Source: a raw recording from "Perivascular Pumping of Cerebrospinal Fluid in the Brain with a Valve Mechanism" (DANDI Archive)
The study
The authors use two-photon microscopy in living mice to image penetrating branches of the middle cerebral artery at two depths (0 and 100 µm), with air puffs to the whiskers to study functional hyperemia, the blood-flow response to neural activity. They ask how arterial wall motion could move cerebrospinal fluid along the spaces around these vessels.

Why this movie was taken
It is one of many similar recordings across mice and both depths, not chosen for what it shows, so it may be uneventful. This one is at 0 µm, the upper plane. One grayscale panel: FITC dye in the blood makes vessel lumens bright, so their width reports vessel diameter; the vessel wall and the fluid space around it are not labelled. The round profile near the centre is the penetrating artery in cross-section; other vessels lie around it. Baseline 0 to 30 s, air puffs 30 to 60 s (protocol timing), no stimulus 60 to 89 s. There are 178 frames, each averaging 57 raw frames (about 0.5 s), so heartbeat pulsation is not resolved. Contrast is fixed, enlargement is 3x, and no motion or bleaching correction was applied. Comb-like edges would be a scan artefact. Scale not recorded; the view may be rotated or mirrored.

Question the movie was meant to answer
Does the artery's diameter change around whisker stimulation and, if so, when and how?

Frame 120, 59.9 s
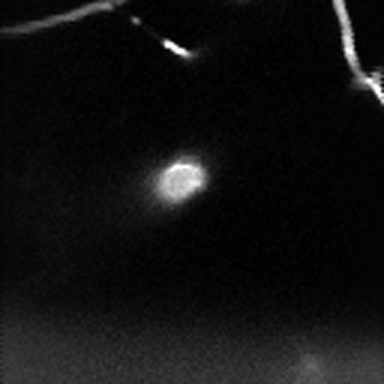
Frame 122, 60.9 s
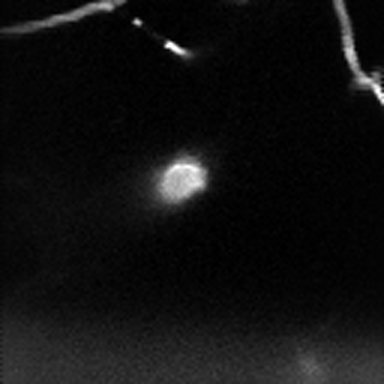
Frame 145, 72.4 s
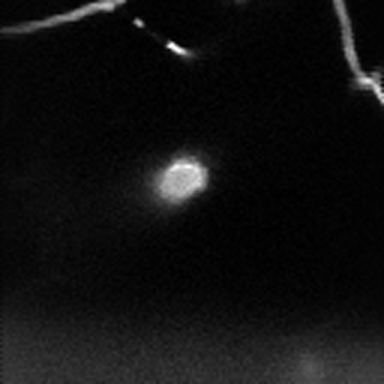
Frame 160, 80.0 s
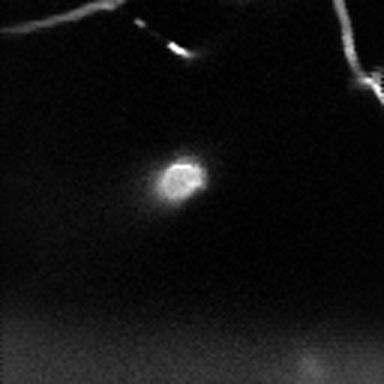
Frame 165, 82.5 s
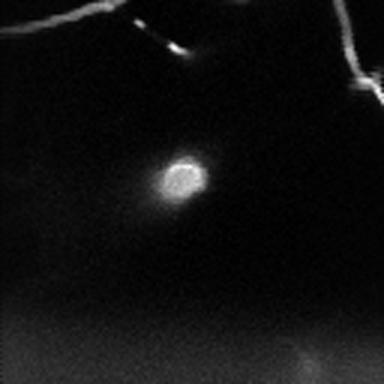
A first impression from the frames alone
A lodged cell or cell train slips once, then creeps along the capillary for about 29 s without changing length. Seen: from 59.9 s a dark stretch splits the bright plasma column. Both its edges jump about half a capillary width within half a second. They then move away from the junction by most of another width until 89.0 s, while neighbouring vessels hold position. Known: cells exclude plasma dye, and lodged white cells or red-cell trains can block capillaries. Inference: a stall is usually scored as stopped or flowing. This one looks like a third state, very slow sliding under a small pressure difference, perhaps with friction from the endothelial coat or a stiff white cell. Such a capillary would carry almost no red cells, yet its blockage would not be fixed.

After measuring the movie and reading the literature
A stalled capillary's cells keep creeping forward
In one stall of one mouse brain capillary, a line of trapped blood cells kept sliding forward by about four-fifths of the capillary's width over 29 seconds, while a plug of cells behind it moved about a quarter as fast or less.

What goes against the wider reading comes first. The creeping train is one event: 1 stall, 1 capillary, 1 of 6 movies, with 0 clear repeats in the 5 opened. A test of the plasma-leak explanation came out against its simple form. Cell type, stiffness, coat friction and pressure could not be tested without labels or raw data.

Blood cells exclude plasma dye, so a dark stretch in a bright capillary is taken as cells. At 59.9 s a dark stretch about six capillary widths long settles in the thin branch and stays to the end. Both its ends then move away from the junction, at 0.164 and 0.159 enlarged pixels per second, while its length stays at 32.4 pixels. The travel is about 0.8 of a capillary width. Neighbouring vessels and landmarks on the same capillary do not follow. Dimming or blurring a static pattern does not move both ends forward. The speed is uneven, 0.08 to 0.25 pixels per second, with no final decay.

Averaging 57 raw frames could have made the first 'slip': frame 120 may include the stopping motion, and the upstream plug moves with it. Averaging cannot create a displacement that grows over 57 frames. The 3x enlargement means that the whole creep is only about 1.5 raw pixels, and the view is one optical plane, so motion in depth is unseen.

A second plug next to the junction moves more slowly, 0.006 to 0.060 pixels per second by method, so the plasma pocket between them lengthens by about 0.09 to 0.19. Its total dye rises by only about 10% while it lengthens by about 59%. Either fluid poor in dye enters, or plasma enters and bleaches, or focus and cell shape mislead; earlier stalls give mixed bleaching rates. Against a rigid train, a dim spot inside it stays fixed.

The capillary had stalled 4 times before near the same place; the front clearly moved in 2 of 4. The 'third state' is therefore partly supported: neither freely flowing nor fixed, in this one case, cause open.

The source paper was not found; the record speaks only of arteries. The nearest paper opened, PMC10495839, already says small shifts occur within frames scored as stalls and that a speed cutoff may be needed. What remains is a measured example with two plugs at different speeds. It is a new case of a known kind.

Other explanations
1. Tissue or focus drift, under 5% for the train edges. For: pocket and tail brightness vary oppositely (-0.82). Against: landmarks hold and blur would spread the pocket edges apart.
2. Dimming or threshold effects, under 5% for the train edges. Against: the spike-in and constant length. They remain a problem for reading dye content.
3. Single stiff white cell, 15-20%. For: a known cause of stalls. Against: dark length is about six capillary widths; no leukocyte label.
4. Water entering and diluting the pocket, 10-15%. For: total dye is nearly constant while the pocket lengthens. Against: brain capillary walls are very poorly permeable to water (established knowledge); bleaching, or altered cell ends, could mimic it.
5. Flow still winding down after the last burst, about 25%, overlapping with the main explanation. For: 2 of 4 earlier stall fronts moved. Against: speed is again about 0.25 px/s in the last 7 s.

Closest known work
NEAREST: PMC10495839 (opened), stall detection by Bessel two-photon. Same: it states that the same red cells in successive frames count as stalled, as even small shifts mean only speeds of order µm/s, and that faster imaging would need a speed cutoff. Left as new here: one measured train, with edge speeds, constant length and a slower plug behind it.
PMC10647121 (opened): a caption reports stalled oxidised red cells while 'some RBC flow slowly through the capillary'. Differs: injected damaged cells; video not seen.
PMC12340613 (opened): repeated spontaneous stalls in healthy mice; point measurements, no cell displacement.
PMC11537984 (opened): transient and prolonged blocks near pericyte somata, shadows in dyed plasma; no creep in passages read.
PMC8962364 (opened): stalls scored from OCT signal drop; no creep in passages read.
PMC13334891 (opened): the words searched gave no match.

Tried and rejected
Drift, focus, dimming, blur and threshold as causes of the train-edge motion (rejected). Steady speed (rejected). Plasma leak as shown by pocket dye (came out against simple leak). Bleaching measured from earlier stalls (mixed: +0.008, -0.016, -0.024 log units/s). Exact plug speed (depends on method, 0.006-0.060 px/s). Internal spot as part of the train (it stays fixed). Link to the air puffs: the last stall begins at 59.9 s, but low-signal frames also fill 57% of baseline and 49% of puff frames, so one event gives no evidence. A last search was refused at the limit.

